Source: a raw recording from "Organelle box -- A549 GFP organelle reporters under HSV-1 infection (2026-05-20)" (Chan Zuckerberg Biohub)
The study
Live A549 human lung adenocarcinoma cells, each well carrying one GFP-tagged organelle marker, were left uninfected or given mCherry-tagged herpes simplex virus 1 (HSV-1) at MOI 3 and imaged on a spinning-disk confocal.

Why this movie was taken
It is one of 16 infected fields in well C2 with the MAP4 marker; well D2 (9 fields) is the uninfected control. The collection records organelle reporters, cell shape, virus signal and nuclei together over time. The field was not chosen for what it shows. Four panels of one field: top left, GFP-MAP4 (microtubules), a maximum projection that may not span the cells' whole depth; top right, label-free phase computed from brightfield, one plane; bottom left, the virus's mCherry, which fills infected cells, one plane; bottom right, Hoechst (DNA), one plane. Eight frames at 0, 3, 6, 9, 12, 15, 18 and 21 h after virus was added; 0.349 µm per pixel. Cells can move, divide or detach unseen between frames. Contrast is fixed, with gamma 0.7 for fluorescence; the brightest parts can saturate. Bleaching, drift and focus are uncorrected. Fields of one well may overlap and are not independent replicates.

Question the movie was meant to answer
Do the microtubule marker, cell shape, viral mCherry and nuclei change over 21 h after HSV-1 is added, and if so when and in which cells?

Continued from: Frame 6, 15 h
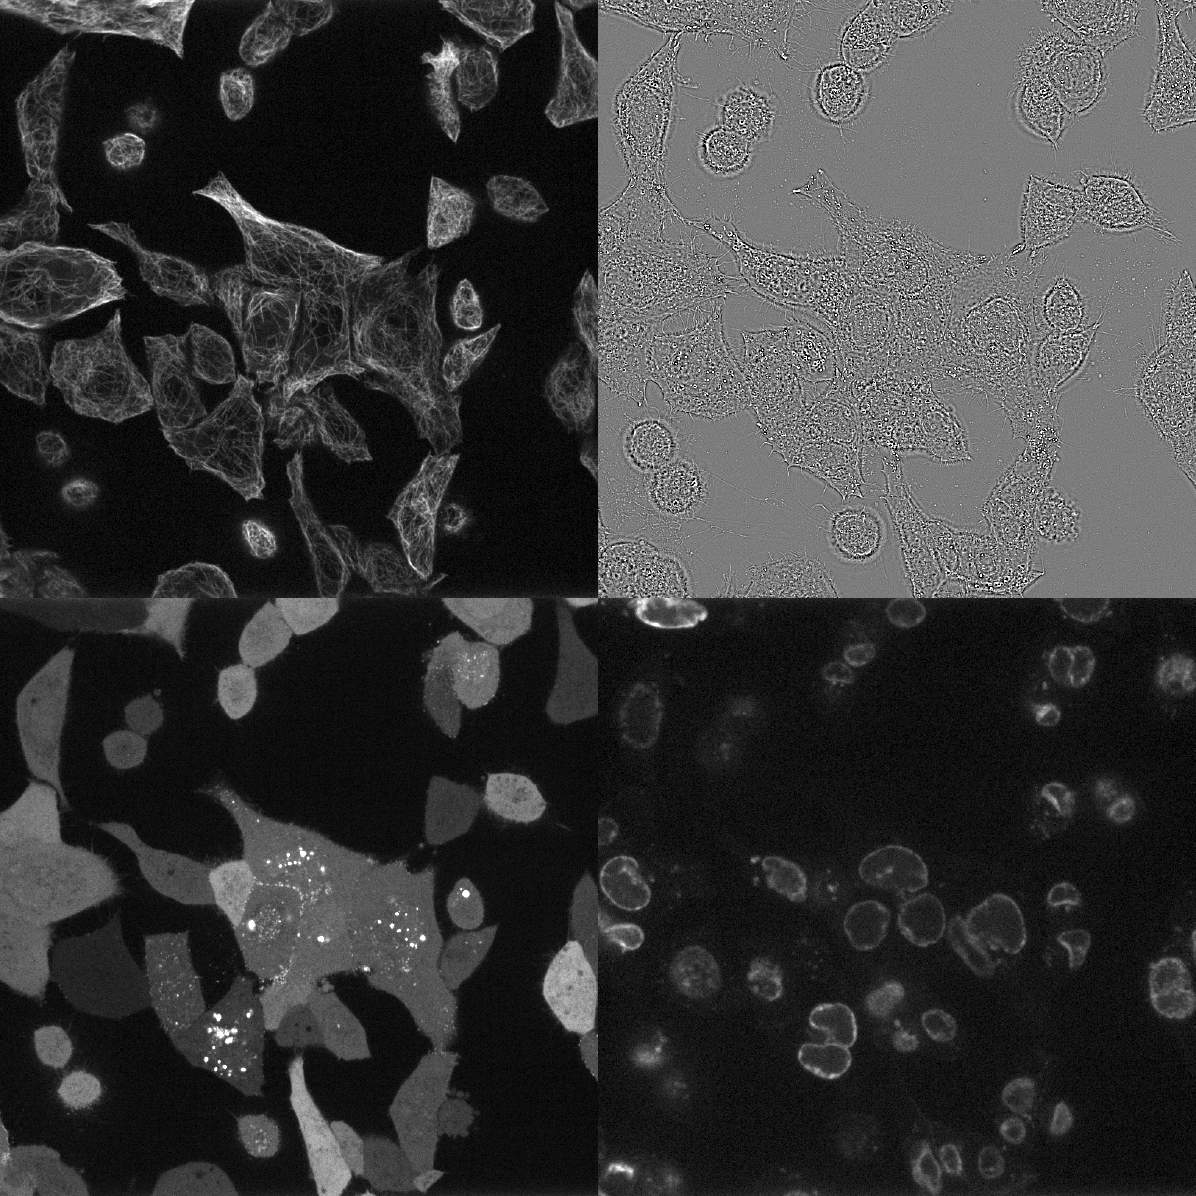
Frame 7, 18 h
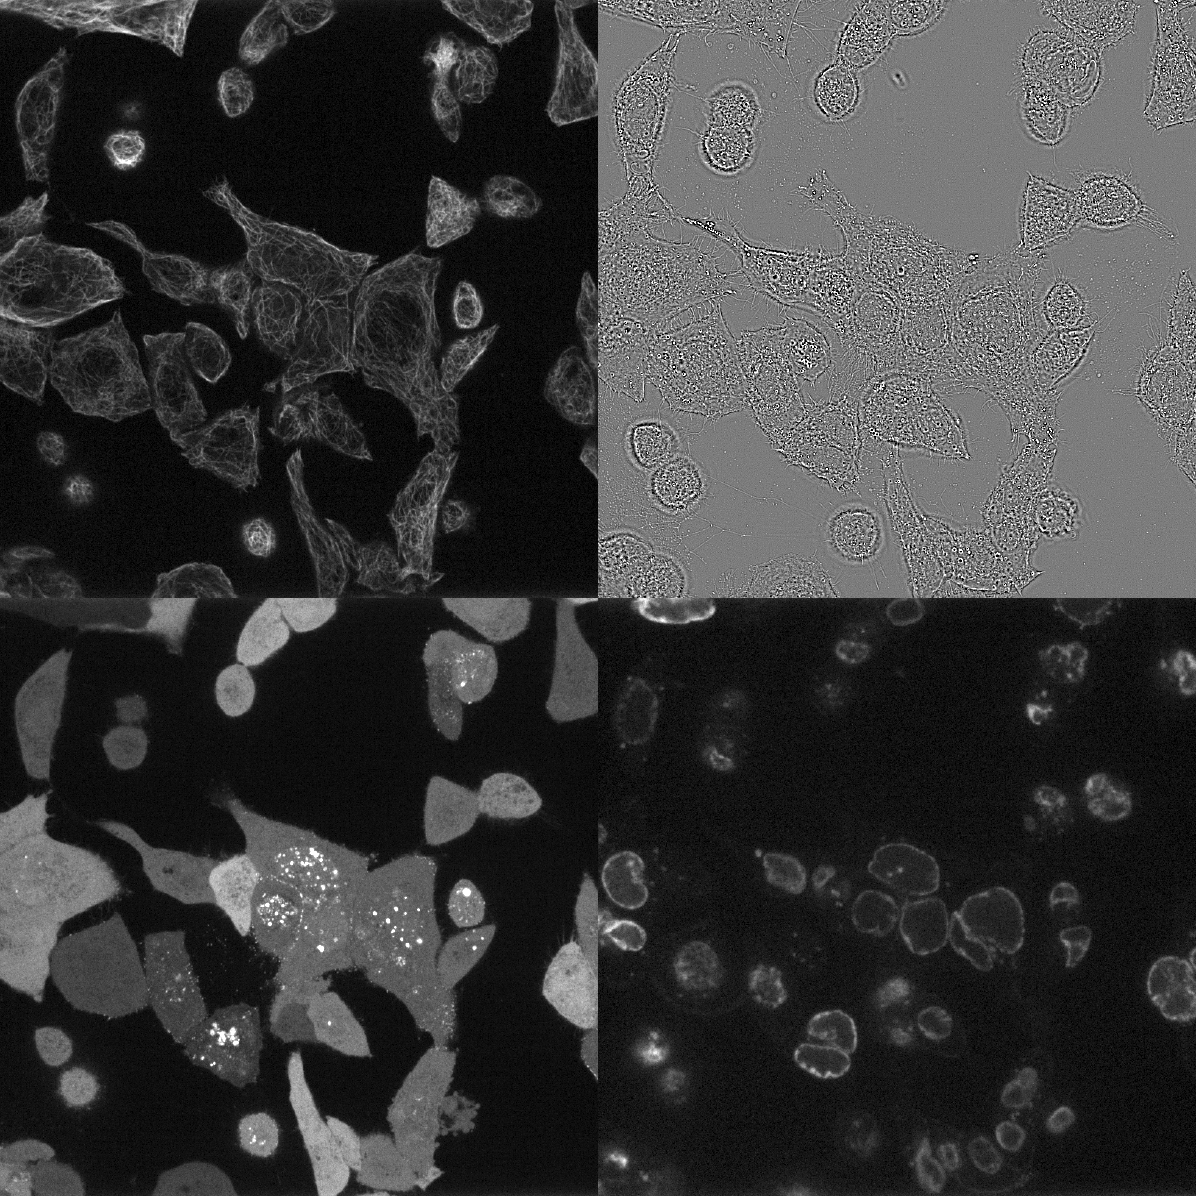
Late infection is now mostly intensifying in cells that already express viral genes. The respread polygon cell left of the island has brightened clearly in mCherry, yet its chromatin stays textured without a distinct rim and its microtubule mesh persists, so expression can precede any clear nuclear or microtubule change.

Rimmed island nuclei are swelling. The larger nucleus of the right cell has grown by nearly a third since 15 h, and its second nucleus is now rimmed too. In other work nuclear volume rises as replication compartments enlarge (PMC5473834). mCherry puncta have multiplied inside the upper and central nuclei and gathered into a tight cluster at the notched nucleus of the triangular cell, as accumulating viral assemblies or protein aggregates might.

Island cells are pulling apart. The triangular cell has withdrawn its apex, and the central cell has rounded within its neighbours, its ring of marginal puncta tightening as its microtubules curve into an oval. Weaker adhesion and altered contractility probably contribute.

The upper and right cells stay level in mCherry while the MAP4-poor line between them persists, so fusion remains open. The first positive cell's two-lobed rim has become clumped and broken, perhaps from late nuclear damage or a focus shift.

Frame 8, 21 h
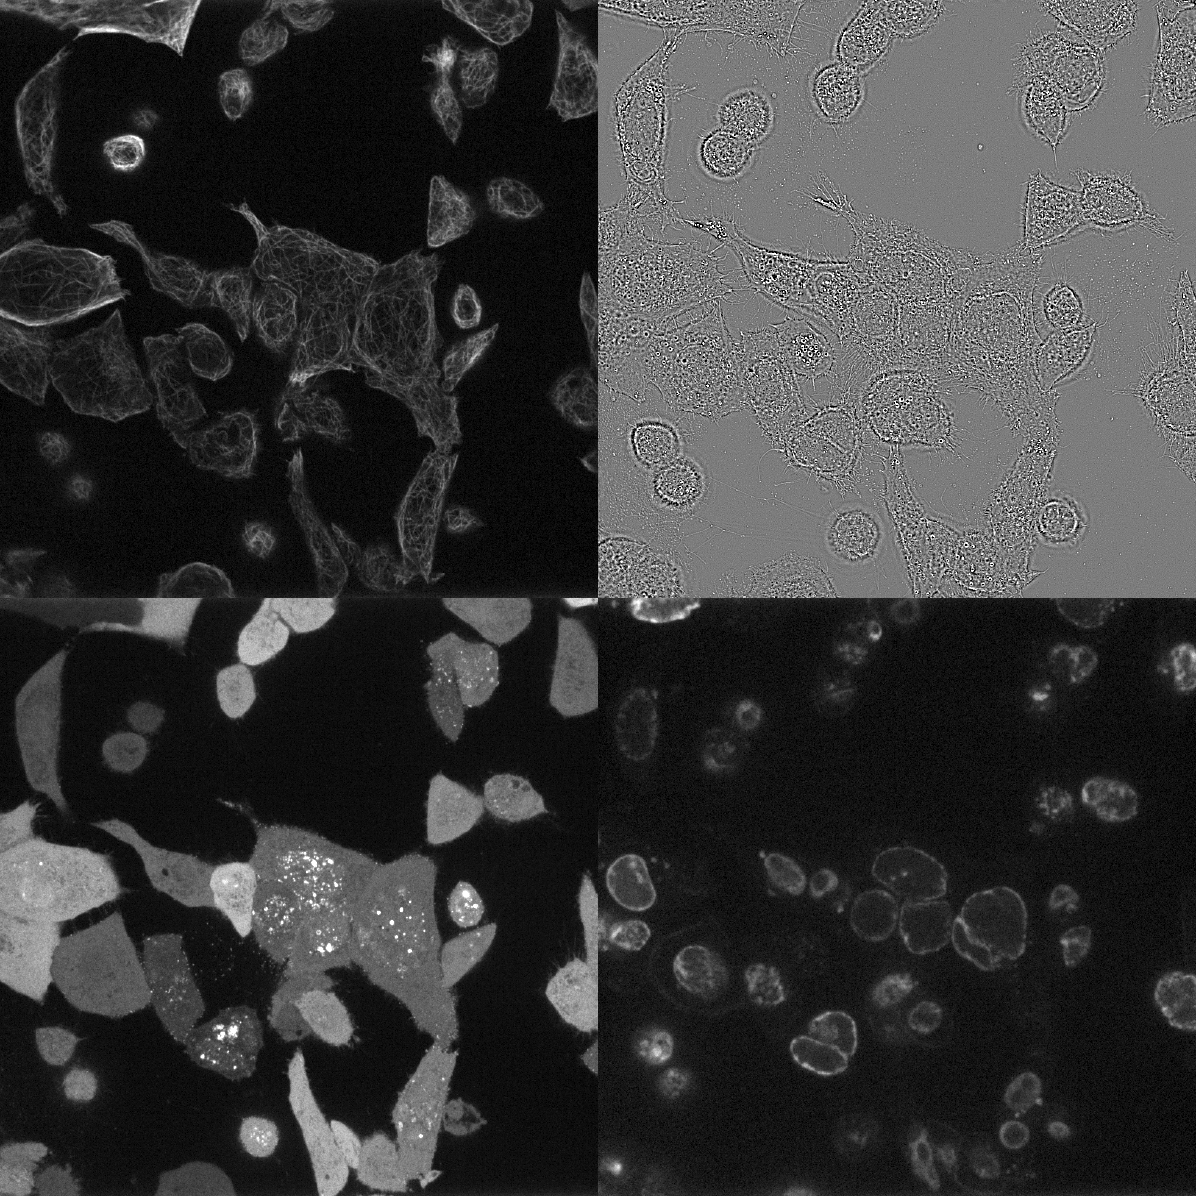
Late infection is now mostly remodelling of cell shape and nuclei, since nearly every visible cell already expresses mCherry. The clear exception is the small ringed cell, still at background and with no visible nucleus; it may be an enucleate fragment, unable to transcribe virus, or its nucleus may lie out of plane.

The upper island cell has drawn its apex down to a thin tether, the triangular cell has rounded further with its filaments curving around its interior, and the pointed cell below the island has become an oval fringed with retraction fibres. The left-edge cell keeps its marginal bundles and nearly the same area while its interior filaments thin further, so here the interior array is being lost rather than packed into the edge.

mCherry puncta have increased inside the lower central nucleus and appeared in the lower-right cell, partly within a nucleus, extending the accumulation. The oval cell's mCherry-free spots persist as rounded holes without clear enlargement.

Island nuclei keep thin rims and are still swelling; the right cell's larger nucleus has nearly doubled in area since 9 h. The polygon cell's nucleus now shows a partial rim, perhaps a delayed takeover. Many cells remain attached, but uninfected cells have meanwhile filled their gaps and kept textured nuclei, so retraction and rims go with the infected well, though rounding cannot be tied to virus in each cell.

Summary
Interphase microtubules help A549 cells stay spread and carry cargo between centre and edge; HSV-1 uses this transport while taking over the nucleus. At 0 h the cells formed joined islands with filamentous MAP4 arrays and textured nuclei, and no detectable mCherry. By 3 h one cell expressed faint mCherry and two were barely positive, while many negative cells were already narrowing or rounding. At 6 h expression had spread, and several positive nuclei had bright Hoechst rims around dark interiors, consistent with replication compartments displacing chromatin. By 9–12 h most cells were positive, and latecomers brightened through 15–18 h, when rimmed island nuclei also swelled; the largest nearly doubled in area from 9 to 21 h.

Microtubules followed several courses: marginal rings, sparse filaments, edge bundles or retained meshes. The network was not replaced by globular remnants, as reported in HSV-1-infected Vero cells (PMC2882321). mCherry puncta accumulated mainly inside the rimmed nuclei of the central island, with some at cell margins. By 21 h nearly every visible cell was positive and many had contracted, yet many remained attached. A small ringed cell with no visible nucleus stayed negative. Many arrays were sparser; general MAP4 dimming could reflect bleaching, expression or loss.

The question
The movie answers partly. All four features change. mCherry is clear in one cell at 3 h, spreads at 6–9 h and reaches nearly all visible cells by 21 h. Nuclear rims are clear in several cells from 6 h and persist in the island through 21 h. Microtubules change from 3 h in the first positive cell, later or little in others. Cell shape changes earliest and most widely, including in mCherry-negative cells at 3–6 h, so it follows mCherry least closely. In uninfected fields cells stay spread, close their gaps, show no mCherry and keep textured nuclei, so retraction and rims go with the infected well. Control MAP4 is often out of focus, so its intensity cannot be compared. Sampling every 3 h, single planes for mCherry and Hoechst, and one well per condition prevent exact ordering or assigning each rounding to virus.

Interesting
1. Nuclear change and reporter expression can come in either order. The triangular cell's two nuclei showed patchy rims at 6 h before detectable mCherry; the polygon cell was positive at 15 h but only partly rimmed at 21 h. Reporter timing or the pace of replication may differ between cells. Confidence is moderate. Frequent z-stacks with ICP4 and ICP8 reporters would test this.

2. Bright puncta sit inside nuclei, while many brightly filled cells have few. Of the 30 brightest island puncta, 25–29 lay within nuclear outlines at each time from 9 h, although nuclei covered under a third of the area. Viral protein aggregates or capsid assemblies fit better than lysosomes; some fluorescent capsid-protein fusions form nuclear aggregates (PMC3432071), but the tagged protein here is not stated. Confidence is high for place, low for identity. Capsid and ICP8 staining in z-stacks would separate these.

3. Retraction can reverse: the polygon cell contracted by 12 h, respread with a filament mesh by 15 h as mCherry appeared, then brightened. Early rounding may be an adhesion or stress response rather than commitment to death. Confidence is fairly high for reversal, low for cause. Compare UV-inactivated virus, with paxillin imaging and ROCK inhibition.

